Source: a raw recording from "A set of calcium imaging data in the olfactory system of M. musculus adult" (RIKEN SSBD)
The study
In vivo two-photon GCaMP imaging at several stages of the mouse olfactory system (sensory neuron cell bodies, their axon terminals in glomeruli, mitral/tufted cells), comparing activity during nasal airflow and during odors at several dilutions. Narrow strips were scanned at about 28 Hz to follow single sniff cycles.

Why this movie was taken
It is one of many recordings in the collection, not chosen for what it shows, and may be uneventful. A tracheotomized living mouse received artificial sniffing, one cycle per 0.6 s (inferred), and valeraldehyde 1:100 (inferred from the label) for 12 s. Onset near 55 s is inferred from other trials, so the odor would end near 67 s. GCaMP3 reports calcium in mitral/tufted cells, probably dendrites in glomeruli (inferred). Both panels show the same 294 x 24 µm strip, 0.66 µm per pixel, enlarged 3x. Top: gray fluorescence, lightly smoothed. Bottom: dF/F against the 48-53 s mean, blurred 4 µm: black no change; red +30%, yellow +80%, white +150% or more; blue -25%, cyan -50%. 304 frames, 0.092 s apart, each the mean of 3 scans, cover 48.0-75.9 s of an 81 s recording. There is no motion or bleaching correction, and detector offset is not subtracted.

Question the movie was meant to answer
Does the calcium signal in this strip change during sniffing and odor exposure, and if so where and when?

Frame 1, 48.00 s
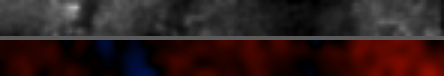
Mitral and tufted cells, the output neurons of the olfactory bulb, are being sampled here, probably where their apical dendrites branch inside glomeruli. Each glomerulus normally collects axons from sensory neurons sharing one odorant receptor. Their glutamate excites the tufts, while periglomerular and short axon cells restrain both sides. Calcium enters the dendrites through voltage-gated channels and NMDA receptors, and GCaMP3 reports it with a lag of some hundreds of milliseconds, so rapid sniffs may partly blur together. Airflow alone can drive this pathway, since many sensory neurons are also mechanosensitive. The experiment asks how that airflow rhythm, paced by artificial sniffs, interacts with valeraldehyde, expected near 55 s.

The strip crosses several patches of mottled neuropil separated by dim gaps, perhaps neighbouring glomeruli with cell bodies or vessels between them; one compact bright spot may be a soma or thick dendrite. Before odor, the tissue is not uniformly at its mean: the neuropil at the end farthest from that spot sits about 12% above baseline on average, the middle about 6% and the bright-spot patch about 4%, while a small zone past the dim gap is slightly below. This could be one phase of a sniff-locked calcium cycle or spontaneous activity, but a single frame cannot separate these from noise or slight tissue movement.

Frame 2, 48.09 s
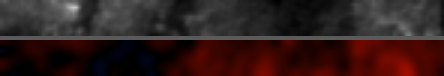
The mitral and tufted dendrites show no clear new calcium event over this 0.09 s, which is only about one-seventh of an artificial sniff. The neuropil farthest from the compact bright spot is still about 12% above its mean. Because the elevation covers the same broad region in two successive frames, photon noise alone is a less likely explanation. Calcium left from a recent sniff-driven or spontaneous burst could look like this, since GCaMP3 decays over several hundred milliseconds.

The neuropil in the middle of the strip is slightly higher than before, at about 8%, while the patch past the dim gap stays at or just under baseline. If this is real, neighbouring glomeruli may be receiving different amounts of drive. The step is small and patchy, but the fine processes at the far end keep their place, so sideways tissue movement is unlikely to account for it. Rhythmic drive would have to recur about every 0.6 s.

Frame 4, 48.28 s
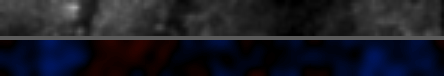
Calcium in the mitral and tufted dendrites probably fell over this 0.18 s as a sniff-driven or spontaneous rise ended. The far neuropil drops from about 12% above its mean to 4%, then to 6-7% below. The middle neuropil falls mostly in the second step, and the bright-spot patch falls with them, from about 3% above to 7-8% below, so both ends of the strip move together. As excitation stops, pumps and exchangers clear calcium and GCaMP3 releases it. Dipping below the mean need not signal inhibition: if the reference averages over several sniff cycles, each trough would lie below it.

The fall is fast for GCaMP3, so a simple lingering decay fits less well than a short burst ending. The processes at the far end stay in place as they dim; a small focus shift cannot be excluded.

The patch just past the dim gap does not follow. It rises to only about 3% above its mean, small enough to be noise.

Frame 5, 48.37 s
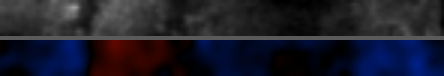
The mitral/tufted dendrites in the patch just past the dim gap appear to gain a little calcium while those elsewhere keep losing it. This patch climbs from about 3% to 7% above its mean, and the far neuropil slips further, to about 12% below, with the bright-spot patch at about 8% below. The rise fills a patch roughly 40 µm wide up to the gap, so pixel noise alone is less likely, but it is small.

If the patch belongs to a separate glomerulus, its sensory input may arrive later in the sniff. In other work, glomeruli differ in sniff phase, and tufted and mitral cells prefer different phases (PMC7378796). One small rise cannot show a phase difference; the same order would have to recur with each sniff. Periglomerular and short axon cell inhibition could also hold neighbours down, but the far decline may be only passive calcium clearance. A sideways shift would mainly affect edges, whereas this patch brightens throughout; a focus change remains possible.

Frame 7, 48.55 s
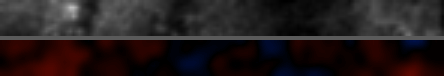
Calcium in the mitral and tufted dendrites is probably beginning to recover where it had fallen, while it declines in the patch past the dim gap. That patch is still about 6% above its mean at mid-interval, then drops to about 3%. The bright-spot patch climbs from about 8% below to 6% above, and the far neuropil returns from 12% below to 2-3% above, in two roughly equal steps.

The far recovery comes about 0.55 s after the first elevated frame, close to one artificial sniff, so new sensory input is probably starting another cycle. It has not yet reached the initial 12%. The bright-spot patch fell and is now rising together with the far neuropil, as expected if both receive the same airflow pulse.

The structures stay in place to within a small fraction of a micrometre, so sideways movement does not explain the recovery, although a focus change could add to it.

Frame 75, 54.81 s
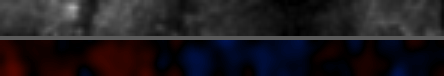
Calcium in the mitral and tufted dendrites rises and falls with a steady 0.6 s rhythm, most simply the artificial sniff, and no odor response has begun. Throughout this interval the far neuropil swings about 12% either side of its mean, the bright-spot patch about 6% and the middle neuropil about 5%, all peaking together. In the last cycle the far neuropil sinks to 17% below its mean, climbs to 11% above it within about 0.28 s, then returns to baseline in about 0.18 s, as expected if each airflow pulse briefly drives sensory input before calcium is cleared.

The patch past the dim gap barely takes part: its sniff-locked swing is only about 1%, too weak to give it a phase, although it ends about 5% above its mean. The small early rise there therefore does not recur as a delayed sniff response. Its glomerulus probably receives little airflow drive, or inhibition cancels it.

The rhythm scales the far neuropil's brightness almost evenly without moving its structures, so sideways movement is an unlikely source. A focus change locked to the pump remains possible.

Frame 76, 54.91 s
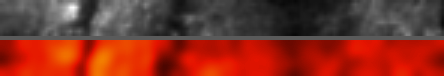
Mitral and tufted dendrites along almost the whole strip brighten together, most simply read as calcium entering at the first odor-driven burst, close to the inferred 55 s onset. From near or slightly below baseline, the patch past the dim gap reaches about 40% above its mean, the bright-spot patch about 36%, the middle neuropil about 28% and the far neuropil about 26%. Valeraldehyde at 1:100 is strong enough to probably recruit many receptor types, so several glomeruli could be excited at once.

The jump begins near 54.85 s, about 0.2 s after the previous far-neuropil peak. It therefore arrives near the low point of the airflow cycle, a little before the next airflow-driven rise was due. That fits the first odor-laden sniff acting faster than airflow alone, because strong receptor input brings neurons to threshold sooner. The patch past the gap, which hardly followed the airflow rhythm, is among the strongest here, so odor probably reaches it through its own receptor.

One 0.09 s frame is very fast for GCaMP3, and a shift at valve switching could contribute; but the gaps rise least and the structures stay in place, so stray light or brain movement alone fits poorly. Persistence would favour odor.

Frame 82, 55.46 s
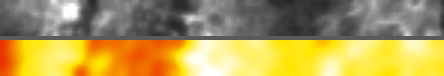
Mitral and tufted dendrites along most of the strip enter a strong, sustained calcium response, which supports odor-driven sensory input. The rise is steep until about 55.2 s, then flattens. The bright-spot patch peaks near 105% above its mean at 55.2-55.3 s and eases to about 95%. The far neuropil rises more slowly to about 105%, and the middle neuropil reaches about 120%.

The patch past the dim gap behaves differently: it was among the first to rise, peaks near 65-70% at 55.0 s, then slips to about 55% while its neighbours climb. This makes a shared gain change unlikely, and movement fits poorly because structures stay in place. The patch may belong to a separate glomerulus whose early excitation is cut back by periglomerular or short axon cell inhibition, though weaker or briefer receptor input would look similar.

The bright-spot patch's small dip may be a shallow sniff trough. The middle and far neuropil only level off, perhaps because slow GCaMP3 decay bridges bursts or firing persists there. The dim zone before the far neuropil also rises to about 95%, possibly partly scattered light from out-of-focus dendrites.

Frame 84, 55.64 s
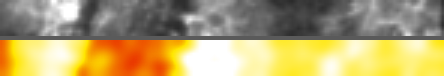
Mitral and tufted dendrites are being driven harder in only part of the strip, so the odor response is becoming more uneven between patches. The bright-spot patch climbs from roughly 80-110% to about 110-140% above its mean. The middle neuropil, around a dark, soma-sized disc, passes 150%, where the display saturates and hides any further rise. Both gain over two successive frames, about 0.6-0.7 s after the first jump, so a second odor-laden sniff may be adding calcium to what remains from the first. Continuous firing with slow GCaMP3 accumulation could look the same.

The far neuropil holds near 80-120%, so its calcium entry and clearance are roughly balanced. The patch past the dim gap stays around 45-55%, with its brightest process slipping slightly. Structures barely move, so local differences in receptor input or inhibition fit better than tissue movement. The low patch's failure to climb is consistent with restraint by periglomerular or short axon cells, but weak or adapting input remains equally possible.

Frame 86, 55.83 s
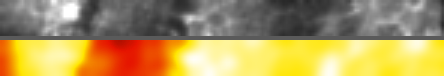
Calcium entry into the mitral and tufted dendrites probably slackens after the second odor-driven burst, so clearance now outpaces it in several patches. The middle neuropil falls from above 150% in its brightest part to about 110-150% of its pre-odor mean over two steps, and the bright-spot patch eases from 110-140% to about 100-120%. The far neuropil stays near 105-110%, so its drive or slower clearance still sustains it. This shallow fall could be a sniff trough riding on accumulated calcium, but only another rise would confirm it.

The patch past the dim gap loses most in relative terms, from about 50% to 35%, its brightest process dimming in place. It had already been slipping while its neighbours climbed, so a sniff trough alone does not explain it. Growing inhibition from periglomerular or short axon cells, or adapting receptor input, probably cuts its drive; a small focus shift could add to the dimming.

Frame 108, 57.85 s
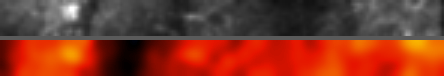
Mitral and tufted dendrites have moved from a strong initial odor response to a weaker, sniff-paced one, although odor should still be present. Three more bursts follow about 0.6 s apart, near 56.3, 56.9 and 57.5 s, each smaller than the last: the bright-spot patch peaks at about 98, 86 and 77% above its mean, the middle neuropil at about 106, 80 and 65%. In the last cycle the bright-spot patch rises from about 50% to 77% in 0.2-0.3 s, then falls to about 42%. The far neuropil follows the same rhythm with peaks about 0.06 s later, a difference not seen before odor, perhaps because its odor input is slower to reach threshold. "Sustained" now describes only the raised floor. Receptor adaptation, presynaptic inhibition of sensory terminals and local interneuron inhibition could all weaken each burst.

The patch past the dim gap has almost lost its response, draining from about 35% to 5-10% over two seconds with only small bumps at each sniff. Structures stay recognizable, so movement alone fits poorly. This patch's excitation was probably brief or is now offset by inhibition, but baseline calcium alone cannot show active suppression.

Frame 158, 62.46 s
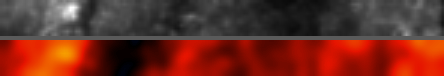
Mitral and tufted dendrites now answer the odor mainly as separate sniff-paced bursts, and the accumulated calcium between bursts has largely drained from the middle neuropil. Burst follows burst every 0.6 s. The middle neuropil's peaks shrink from about 50% above its mean to 27%, with troughs at 7-10%, and the far neuropil's from about 60% to 35%, with troughs near 15%. The bright-spot patch is weakened least: it peaks at about 72% and then 55%, with troughs near 25%. It still rises over roughly 0.2 s, so its sensory drive persists with each sniff while its neighbours adapt more. Receptor adaptation or growing presynaptic inhibition could do this unevenly; bleaching would not spare one patch's peaks so well. In other work, mitral/tufted dendrites habituated by odor still answered direct nerve stimulation, which places much of that loss in the sensory neurons (PMC4585128).

The patch past the dim gap stays within 0-7% of its mean with faint sniff-timed pulses, which may be light from neighbouring dendrites, and its core sits at or 1-2% below. Four seconds without recovery favours adapted input or lasting inhibition over a passing dip, but so small a deficit could also be bleaching or focus drift.

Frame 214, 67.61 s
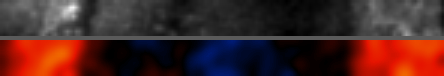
Mitral and tufted dendrites lose their odor drive near 67 s, as expected at the inferred odor end, and fall back on what airflow alone can excite. Until then the middle neuropil still bursts with every sniff, swinging between about 10% and 30-35% above its mean. Its last burst peaks near 66.5 s; the next one fails, and calcium drains to about 13% below the mean by 67.4 s before starting back. So abrupt a loss of whole bursts fits odor leaving, not slow adaptation or bleaching; the undershoot could be brief inhibition outlasting the odor.

The bright-spot patch's peaks had slipped from about 50% to 45%. It gives one weak burst of 24% near 67.0 s, falls to about 9%, then climbs within roughly 0.3 s to 36%.

The far neuropil does the opposite. During late odor it weakens steadily, its peaks falling from about 30% to below 20%, but as the middle goes quiet it recovers, reaching 23% near 67.1 s and 32% at 67.6 s. Odor had therefore probably been holding it down, through lateral or presynaptic inhibition or by adapting shared receptors, and airflow input is now released. The patch past the dim gap sinks from just above its mean to 0-5% below.

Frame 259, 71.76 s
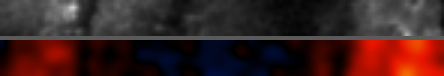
Mitral and tufted dendrites now follow an airflow-paced rhythm again, about 4-5 s after the inferred odor end, riding on calcium that is still raised at both ends of the strip. The bright-spot patch's average sinks from about 30% to 16% above its mean, its peaks from 35-40% to about 25%, while each sniff still adds about the same amount, 8-9% either side. Its floor is therefore draining, as expected if lingering odor clears or receptors deactivate.

The far neuropil stays higher, swinging between about 18-20% and 40-48%. The sniff-locked swing is about the size it was before odor, roughly 12% either side, so the difference is mainly a raised floor. Lingering odor, rebound as interneurons relax, or sensory terminals recovering from presynaptic inhibition could all hold it up. Its peaks also come about 0.15 s earlier in the airflow cycle than before odor at first, then slip later, a sign that extra drive is fading gradually. The largest gains, about 65-75%, sit on the fine processes, so a little focus drift could add.

The middle neuropil has resumed its pre-odor airflow swing of about 5% either side, between about 5% below and 4% above its mean: only its odor response has gone. The patch past the gap stays near or about 5% below baseline.

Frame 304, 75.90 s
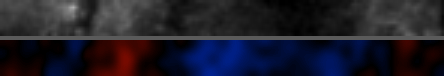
Mitral and tufted dendrites in the patch past the dim gap have gained a sniff-paced response, beginning near 73 s, roughly 6 s after the inferred odor end. Its bursts start at about 15% above its mean and grow to 28% by 75.5 s, with about 40% in the brightest part; the last climbs from 3% in about 0.25 s, then drains to 8%. Before odor this patch swung by only about 1%, so airflow now drives it much harder than it did then. Release from interneuron or presynaptic inhibition, perhaps with rebound, could explain it, as could recovery from adaptation followed by raised excitability. Bleaching could not, and the broad rise in a stable patch makes focus drift less likely.

The bright-spot patch now swings only from about 3% below to 15% above its mean, and the far neuropil from near baseline to 26%, so the raised floors left after the odor have nearly drained. All three patches now peak together to within about 0.02 s, which argues for one shared airflow pulse and against a delayed input to the recovered patch. The middle neuropil drifts to about 5-12% below its mean while keeping its small sniff swing, so it still receives airflow drive; lasting inhibition, bleaching or drift could lower its baseline.

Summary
Mitral and tufted dendrites, probably in glomeruli, take up calcium when sensory axons excite them, while local interneurons restrain both. Before odor, calcium swings every 0.6 s, by about 12% either side of the mean in the far neuropil, 6% in the bright-spot patch and 5% in the middle, all in step; the patch past the dim gap barely takes part. Near 54.85 s almost the whole strip brightens; by 55.6 s most patches are 110-140% up, while the patch past the gap is already slipping from its 68% peak. By 57.85 s the response has weakened into sniff-paced bursts on a raised floor, and that patch is within 10% of baseline.

The middle neuropil bursts with every sniff until 66.5 s, then drops abruptly to about 13% below its mean, which marks the odor leaving. It soon resumes its small airflow swing. The far neuropil, which had weakened through the odor, instead rises again at its end. From about 73 s the patch past the gap begins to follow the sniffs, reaching 28% near 75.5 s.

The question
Yes, for both. Sniffing: the 0.6 s rhythm is present before, during and after odor, strongest before odor in the far neuropil, and it appears in three repeat trials of the same field. Structures shift by far less than a micrometre between peak and trough, so sideways movement does not explain it, though no airflow trace is shown and a pump-locked focus change is not fully excluded.

Odor: the signal rises along nearly the whole strip near 54.85 s, at the same point of the sniff cycle in all four trials, and the middle neuropil's odor bursts last about 12 s, matching the inferred delivery. During odor the bright-spot and middle bursts peak about 0.1 s earlier in the cycle than airflow-driven ones, the far bursts somewhat less. Averaging many cycles resolves this despite the 0.092 s frames and slow GCaMP3.

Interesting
1. The patch past the gap responds early, falls nearly silent during odor, then swings far more strongly late than before odor. In two repeats it sinks about 5% below baseline during odor and recovers to 40-50%; in a third it had not recovered by 76 s. Inhibition followed by release, or adaptation and recovery, could do this. I am confident of the time course here but not the cause. Blocking GABA receptors locally while imaging the sensory terminals would separate these.

2. The far neuropil declines steadily during odor, then steps up when odor ends, from an average of about 13% to 31%. All four trials show this step. Its sniff swing stays about as large as before odor, so mainly the floor is raised. Odor may suppress it through lateral or presynaptic inhibition, with rebound afterwards, or odor may linger. My confidence in the step is high, in the cause low. Varying odor duration while imaging the terminals would test this.

3. Odor advances the calcium peak within each sniff, and the advance shrinks over several seconds after odor ends. Stronger receptor input reaching threshold sooner, then fading as odor clears, is the likely reason. I am fairly confident of the shift, which the repeats share. Recording airflow and odor concentration would show whether neural latency or odor arrival sets it.

